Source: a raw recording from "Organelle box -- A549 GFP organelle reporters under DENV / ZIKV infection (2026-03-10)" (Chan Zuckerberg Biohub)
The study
Live A549 human lung adenocarcinoma cells, each well carrying one GFP-tagged organelle marker, were imaged in 3D every 6 h on a spinning-disk confocal, either uninfected (two replicate wells) or infected with dengue or Zika virus. The collection allows organelle markers and cell shape to be compared across these conditions.

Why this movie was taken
It is one field of an uninfected control well (B5), one of 29 control fields with this marker, and was not chosen for what it shows. Left: GFP-tagged G3BP1, a marker for stress granules, as a maximum projection that may not span the cells' whole depth. Right: the same field in label-free phase, reconstructed from brightfield, one plane. There are only 4 frames, at 0, 6, 12 and 18 h after the first; cells can move, divide or detach unseen between them. Scale 0.353 µm per pixel. Fluorescence is reduced in size and shown at fixed contrast with gamma 0.7; the brightest parts can saturate. Bleaching, drift and focus are not corrected. No virus was added to this well.

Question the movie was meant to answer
Without virus, how is G3BP1-GFP distributed in the cells, and do its distribution, the cells' shape or their number change over 18 h?

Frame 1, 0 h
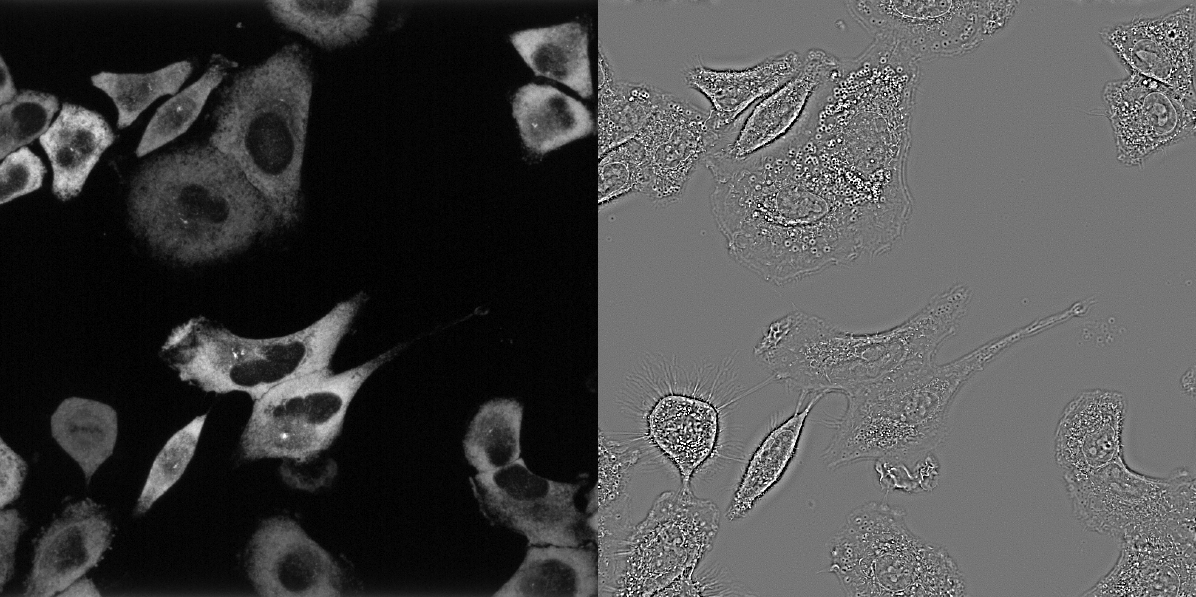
These A549 cells are in a largely unstressed state, with G3BP1 dispersed through the cytoplasm. G3BP1 is an RNA-binding protein. Other work shows that when translation initiation stalls and mRNAs shed their ribosomes, G3BP1 binds the exposed RNA and condenses with it into stress granules, which dissolve on recovery. Flaviviruses such as dengue and Zika interfere with this response, so this virus-free well shows what culture and imaging alone do over 18 h.

G3BP1-GFP fills the cytoplasm and leaves most nuclei dark, including the lobed nuclei of the central pair, so the protein is mainly cytosolic. No cell shows the many scattered granules expected of a full stress response. A few cells hold one or several compact bright foci beside the nucleus; these could be small granules, protein aggregates or lysosomal signal, and one marker cannot separate them.

Expression or cell thickness varies: the broad, flat cells packed with vesicles or droplets look dimmer than the compact spindle-shaped ones. One cell has rounded up on radiating retraction fibres, and its G3BP1 spreads throughout except for a faint dark bar, probably the metaphase plate after nuclear envelope breakdown. The culture is therefore sparse and proliferating, with open space for spreading and migration.

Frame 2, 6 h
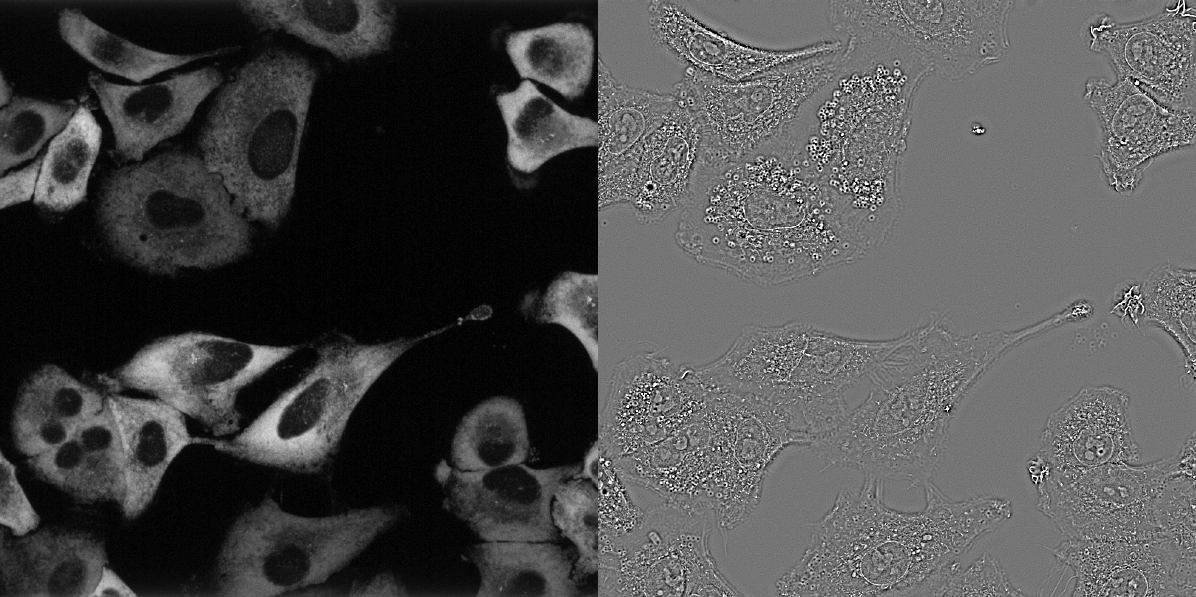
The mitotic cell has left mitosis and has probably divided. In its place lies a flat, dim area whose G3BP1 is excluded from four small round compartments, probably nuclei or nuclear lobes. Faint signs of a border separate them two and two: a thin line crosses between the pairs in the label-free image, the outline is notched, and the vesicles fall into two groups. Two daughters that have just flattened against each other, each with a paired or bilobed nucleus, fit best. Failed cytokinesis is less likely but not excluded, since the division went unseen. Uneven chromosome segregation or irregular envelope reassembly could produce such nuclei, yet the central pair already had lobed nuclei at 0 h, so the shape may simply be common in these cells.

The brighter cell pressed against them is probably the former spindle-shaped neighbour, now spread so thin that its nucleus stands out dark. The central pair have pulled apart, keeping contact through thin processes, and their lobed nuclei have become smooth ovals, perhaps as tension on them changed. One still holds its long process at the same anchor point.

G3BP1 stays diffuse and cytoplasmic through this spreading and migration. Small, weaker puncta remain beside the central nuclei, but the compact bright focus of the process-bearing cell is gone, and no cell shows a widespread granule response.

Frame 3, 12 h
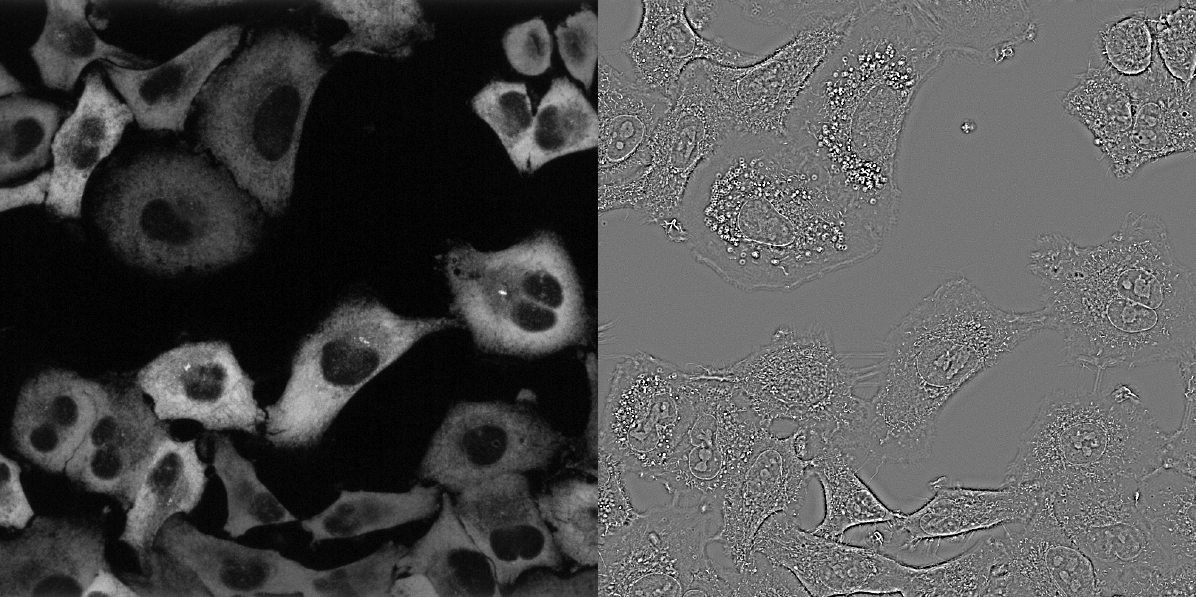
The culture keeps growing, with G3BP1 still diffuse in the cytoplasm; about 32 cells are now in view against about 27 at 6 h. At the upper right edge, two cells have become four smaller ones, and one pair is still rounded side by side, as freshly divided daughters would be. Two narrow cells joined at their tips lie in front of a broad, dim cell at the lower edge. The joined tips suggest recent sisters, but whether the broad cell seen at 6 h divided, or merely shifted as others moved in, cannot be told.

A clear border now separates the two flat daughters of the mitotic cell. Each has a paired or bilobed nucleus, so cytokinesis probably succeeded while the nuclei stayed irregular.

The central pair have drawn further apart, their nuclei now about 52 µm from each other against about 34 µm at 6 h. One has shortened its long process, which now meets a binucleate cell that has moved in from the edge.

A short row of brighter puncta has reappeared beside the nucleus of that process-bearing cell, its partner's weak puncta have given way to one compact focus, and the binucleate cell holds a bright focus too. Their restriction to one juxtanuclear site suggests aggregates or lysosomal signal more than a widespread stress response, but the marker alone cannot settle this.

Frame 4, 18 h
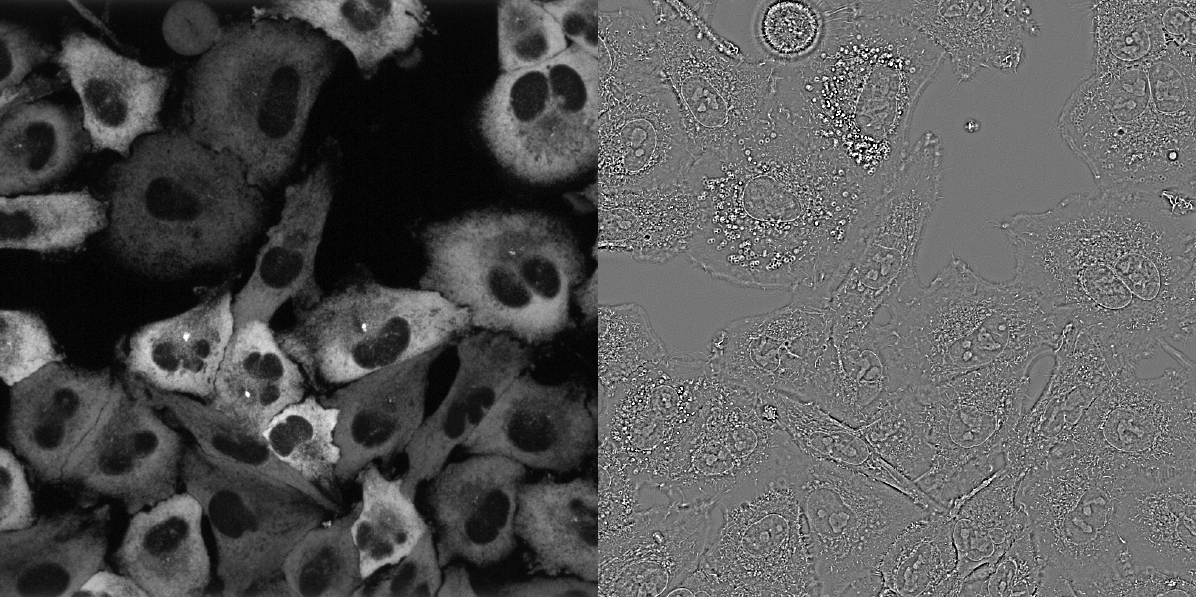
The culture has become nearly confluent in its lower half, where G3BP1-expressing cells now cover about 80% of the area against about 57% at 12 h. Cells have spread and crowded into the open centre, including a dim, elongated cell now reaching across the gap. Roughly 40 cells are in view against about 32, through migration and unseen division. A rounded cell at the top, with diffuse G3BP1 crossed by a faint dark bar and no dark nucleus, is probably in metaphase like the one at 0 h.

G3BP1 remains cytoplasmic with no widespread granule response, so 18 h of culture, crowding and imaging did not visibly trigger one at these time points. The compact foci are nevertheless at their brightest. In the central cell, several small puncta have given way to one focus beside a bean-shaped nucleus. Where its partner lay, two bright cells with lobed nuclei hold one each; they may be its daughters, though no division was seen. Coalescence at a juxtanuclear collection site would fit aggregates or lysosomes, where G3BP1 can reside without stress granules (PMC8586448), but remains a guess. The binucleate cell's focus has faded.

The mitotic cell's daughters remain two bordered cells, supporting completed cytokinesis. At the upper right, one broad cell holds two abutting nuclei where two cells seemed to lie at 12 h. Lobed or multiple nuclei in several cells show that nuclear irregularity occurs here without virus.

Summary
These virus-free A549 cells stay largely unstressed while they spread, migrate and probably proliferate. G3BP1 is an RNA-binding protein that, in other work, condenses with ribosome-free mRNA into stress granules when translation stalls. Here it stays diffuse in the cytoplasm and largely out of interphase nuclei.

At 0 h the culture is sparse, and one rounded cell with G3BP1 throughout is probably in metaphase. By 6 h a flat area with four nuclear compartments lies in its place, already faintly divided two and two. By 12 h a clear border separates two cells, each with a paired or bilobed nucleus, suggesting that cytokinesis succeeded but the nuclei were irregular. The central pair, overlapping at 0 h, move apart until their nuclei lie about 52 µm from each other at 12 h, and one shortens its long process. By 18 h cells crowd the lower half, and another rounded cell with a metaphase-like dark bar appears at the top.

Small bright foci near nuclei come and go in a few cells, and are brightest at 18 h, without a widespread granule response.

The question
The movie answers this partly. All four frames show G3BP1-GFP diffuse and cytoplasmic, with sparse juxtanuclear foci that change between frames but no general shift into granules. Similar sparse foci occur in two other uninfected fields, whereas a dengue-treated field with the same display shows cells full of bright puncta, so such a change would be visible. Shape changes clearly: spindle-shaped cells flatten, processes shorten, and cells fit together as space closes (6–18 h). Cell number in view, counting cells cut by the edge, rises from about 24 to 27, 32 and 40, though unseen division and migration cannot be separated. Cell cover rises from about 31% to 69%.

In other work stress granules form within about 30 minutes of stress and start to dissolve on recovery (PMC10824102), so brief responses could be missed. Without a stressed positive control or a second marker, the foci remain unidentified, and one field cannot represent the well.

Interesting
1. Irregular nuclei. The mitotic cell's likely daughters each hold a paired or bilobed nucleus (6–18 h), and at 18 h an upper-right cell has two nuclei where two cells seemed to lie at 12 h. Chromosome missegregation and, in the second case, cytokinesis regression or cell fusion are possible; lobed nuclei are also common in other uninfected fields. Confidence is moderate for the nuclear shapes and low for the causes. Test: image H2B and a membrane marker every few minutes.

2. Foci in brighter cells. Compact foci sit mainly in cells with strong G3BP1-GFP, often singly beside an indented or lobed nucleus at 18 h. Overexpression could drive aggregation, or lysosomes could collect there. Confidence is moderate for the association and low for identity. Test: co-stain PABP or TIA1, LAMP1, p62 and a centrosome marker, with arsenite as a positive control.

3. Vesicle-rich cells. Two broad, dim cells remain apparently undivided for 18 h while they spread, and their vesicles or droplets lie around the nucleus throughout. In one cell they draw in slightly; in the other they spread outward with the cell. Lipid storage or senescence could explain this. Confidence is high for the persistence, moderate for the opposite shifts and low for the cause. Test: BODIPY, LysoTracker, EdU and senescence-associated β-galactosidase.

